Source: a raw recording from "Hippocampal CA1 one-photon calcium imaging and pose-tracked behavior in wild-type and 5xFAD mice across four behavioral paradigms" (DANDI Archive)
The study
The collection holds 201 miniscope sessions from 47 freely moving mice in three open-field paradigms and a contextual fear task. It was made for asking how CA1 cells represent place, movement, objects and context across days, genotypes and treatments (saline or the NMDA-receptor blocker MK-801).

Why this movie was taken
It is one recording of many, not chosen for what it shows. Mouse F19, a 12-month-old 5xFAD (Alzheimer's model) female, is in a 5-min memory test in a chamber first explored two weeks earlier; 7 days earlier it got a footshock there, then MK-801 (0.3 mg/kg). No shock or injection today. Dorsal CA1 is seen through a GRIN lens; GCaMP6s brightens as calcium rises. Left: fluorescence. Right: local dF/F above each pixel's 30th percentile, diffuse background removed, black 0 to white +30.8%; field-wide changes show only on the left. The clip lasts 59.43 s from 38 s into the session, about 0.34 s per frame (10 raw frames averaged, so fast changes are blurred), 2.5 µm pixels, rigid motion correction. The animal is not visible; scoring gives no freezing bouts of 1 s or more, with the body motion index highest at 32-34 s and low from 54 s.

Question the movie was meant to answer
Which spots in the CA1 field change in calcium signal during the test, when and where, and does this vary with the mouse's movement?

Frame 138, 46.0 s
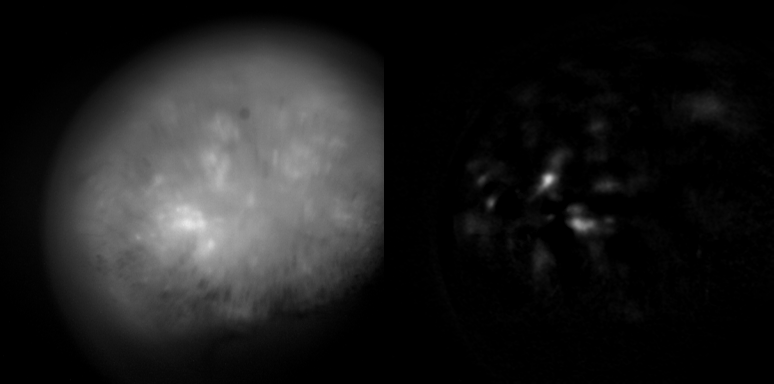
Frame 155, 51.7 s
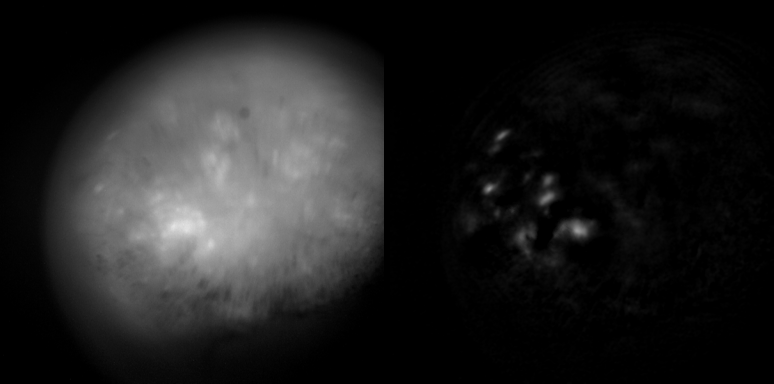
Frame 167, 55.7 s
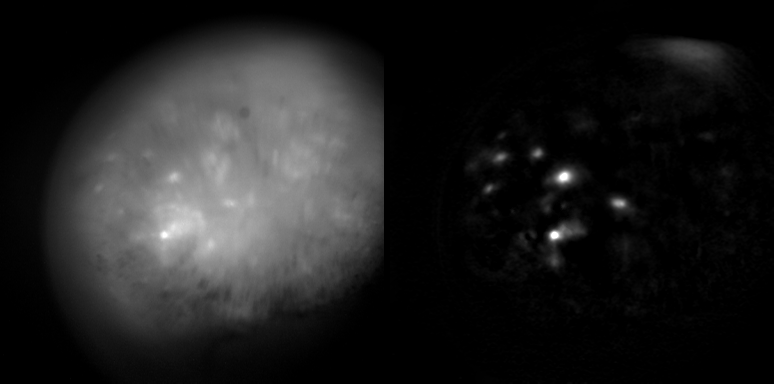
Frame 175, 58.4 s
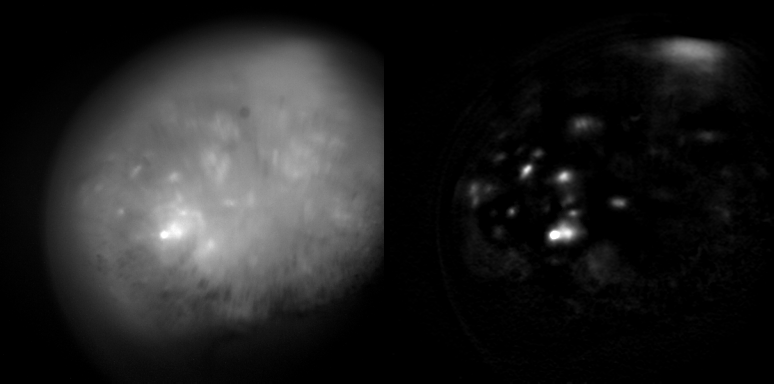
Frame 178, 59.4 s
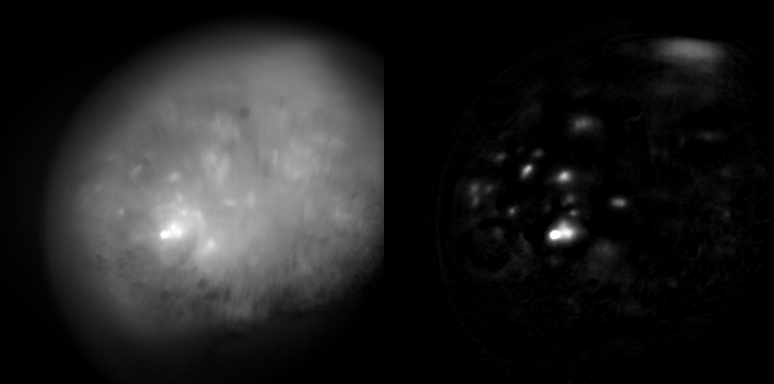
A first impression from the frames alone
A diffuse source seems to creep about 20-25 µm toward the margin soma over some 10 s. Seen: the adjoining source next to the earlier dominant cell is lopsided at 46.0 s, brightest near 49 s, and then its centre lies progressively closer to the margin in successive sheets (50.7, 52.4, 54.1, 55.7 s). It meets the place where the margin soma ignites at 55.1-55.7 s and where a second core appears at 58.1-58.4 s. Compact cells elsewhere hold position, so whole-field drift is a poor explanation. Inference: several overlapping neurons may fire in turn, or calcium may move slowly through a dendritic or astrocytic compartment (the CAG promoter allows astrocytes). The notes treat these stages as separate neighbours and do not mention a steady shift. Distances are eyeballed.

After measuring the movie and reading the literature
Apparent calcium creep is neighbouring spots taking turns
In one glow in one mouse's hippocampus, a sideways creep of calcium signal is best explained as overlapping spots that stay in place and brighten and fade one after another, although the first few seconds of the shift are too blurred to decide.

Limits first. This is one event at one site. The raw 30 Hz kymograph, two-photon and cell-marker tests could not be run. Whole-blob fits do not favour fixed sources: a simulated mover fits as well, BIC slightly prefers a mover, and footprints from other times fit poorly.

The reader saw a diffuse glow creep 20-25 µm toward a soma at the margin. The displacement is real: the centroid moves from 190.5 to 180.7 px between 48 and 54.7 s, about 25 µm, while landmarks stay within 0.28 px.

The creep is better read as a hand-over. One maximum, B, fades nearly in place; in the left panel its crest moves only 1 px over frames 146-166. A second, C, grows in place within about 1 s, and both are present in 7 of 7 frames from 53.1 to 55.1 s. As a control I injected 40 truly moving blobs into quiet parts of the movies: none gave even three two-maxima frames, and the peak never jumped more than 2.6 px, against 7 of 19 frames and 7.2 px here.

Timing agrees. Sites rise in the order B, C2, margin soma (51.7 s), C (52.4-53.1 s), soma again (55.1 s), second core (58 s). C lies between B and the soma but rises after it.

Part of the sequence stays open. The earlier leg, from the dominant cell A to B, is smooth and shows no two-maxima frames (0 of 33). Blur could merge two such close sources, but that is untested. B and C also never appear as separate maxima elsewhere in the clip, though A, C2 and the soma do.

Similar centroid shifts occur in all four other movies, 11 tracks, including wild-type and saline mice; 10 of 11 show two maxima, with 2 of 4 in the main movie. Crowding can produce this too, so it is only a screen. Nothing ties the event to amyloid, MK-801 or memory.

Averaging 10 raw frames blurs order below 0.34 s but cannot create steps 0.7 s or more apart; background subtraction may exaggerate B's small shift; the excerpt ends while the last cells are still bright. That the spots are neurons is inference.

The nearest opened paper, PMC5871355, already models such movies as overlapping fixed footprints with separate time courses. Travelling microwaves (PMC11265795) are 200-300 µm wide, against about 40 µm here. The record does not mention the site. The result is ordinary.

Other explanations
1. Calcium moving slowly through a dendrite or astrocyte (2.5-5 µm/s). For: centroid path, smooth A-to-B leg, BIC, CAG promoter not neuron-specific. Against: two maxima, in-place growth of C, S rises before C. Probability 0.07.

2. Virus-related calcium microwave (PMC11265795). For: AAV GCaMP6s at about 10^13 titre, low speed. Against: those are 200-300 µm wide; B is about 40 µm at half maximum; order not spatial. Probability 0.01.

3. Drift, focus or display. Against: landmarks within 0.28 px; B and C visible in the left panel before dF/F. The background subtraction may add to the 2-3 px right-panel shift of B. Probability 0.02.

4. Different parts of one neuron. C and the second core are 4 px apart and could be one cell; rises seconds apart make one cell for the whole sequence unlikely. Probability 0.02.

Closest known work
Nearest, opened (passages): PMC5871355 (CNMF-E). Same: one-photon endoscope movies modelled as overlapping fixed footprints with separate time courses and blurred out-of-focus light. Differs: a method paper; the passages read describe no apparent creep. Left as new: only this example and a two-maxima check.

PMC11265795, opened (passages): hippocampal Ca2+ microwaves. Same: AAV GCaMP in CA1, 5-25 µm/s. Differs: truly travelling, 200-300 µm wide, two-photon.

PMC11089000, abstract only: astrocytic calcium spreading from processes to soma over seconds; differs: identified astrocytes.

PMC12405281, opened, keyword passages only: one-photon CA1 imaging in 5xFAD fear conditioning; those passages say nothing of moving sources.

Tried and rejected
Component count and variance explained: a simulated mover scores as well. Footprints from the rest of the clip: poor fit. Gaussian fixed v moving and BIC: inconclusive, slightly for a mover. Centroid alone cannot separate creep from hand-over. Tracker counts are a screen; in the main movie it flagged frames 117-149 at this site, not the 49-55 s step. The test that discriminated is two coexisting maxima with injected movers as control. Not run: raw 30 Hz kymograph, two-photon, cell markers, relation to the mouse's movement.

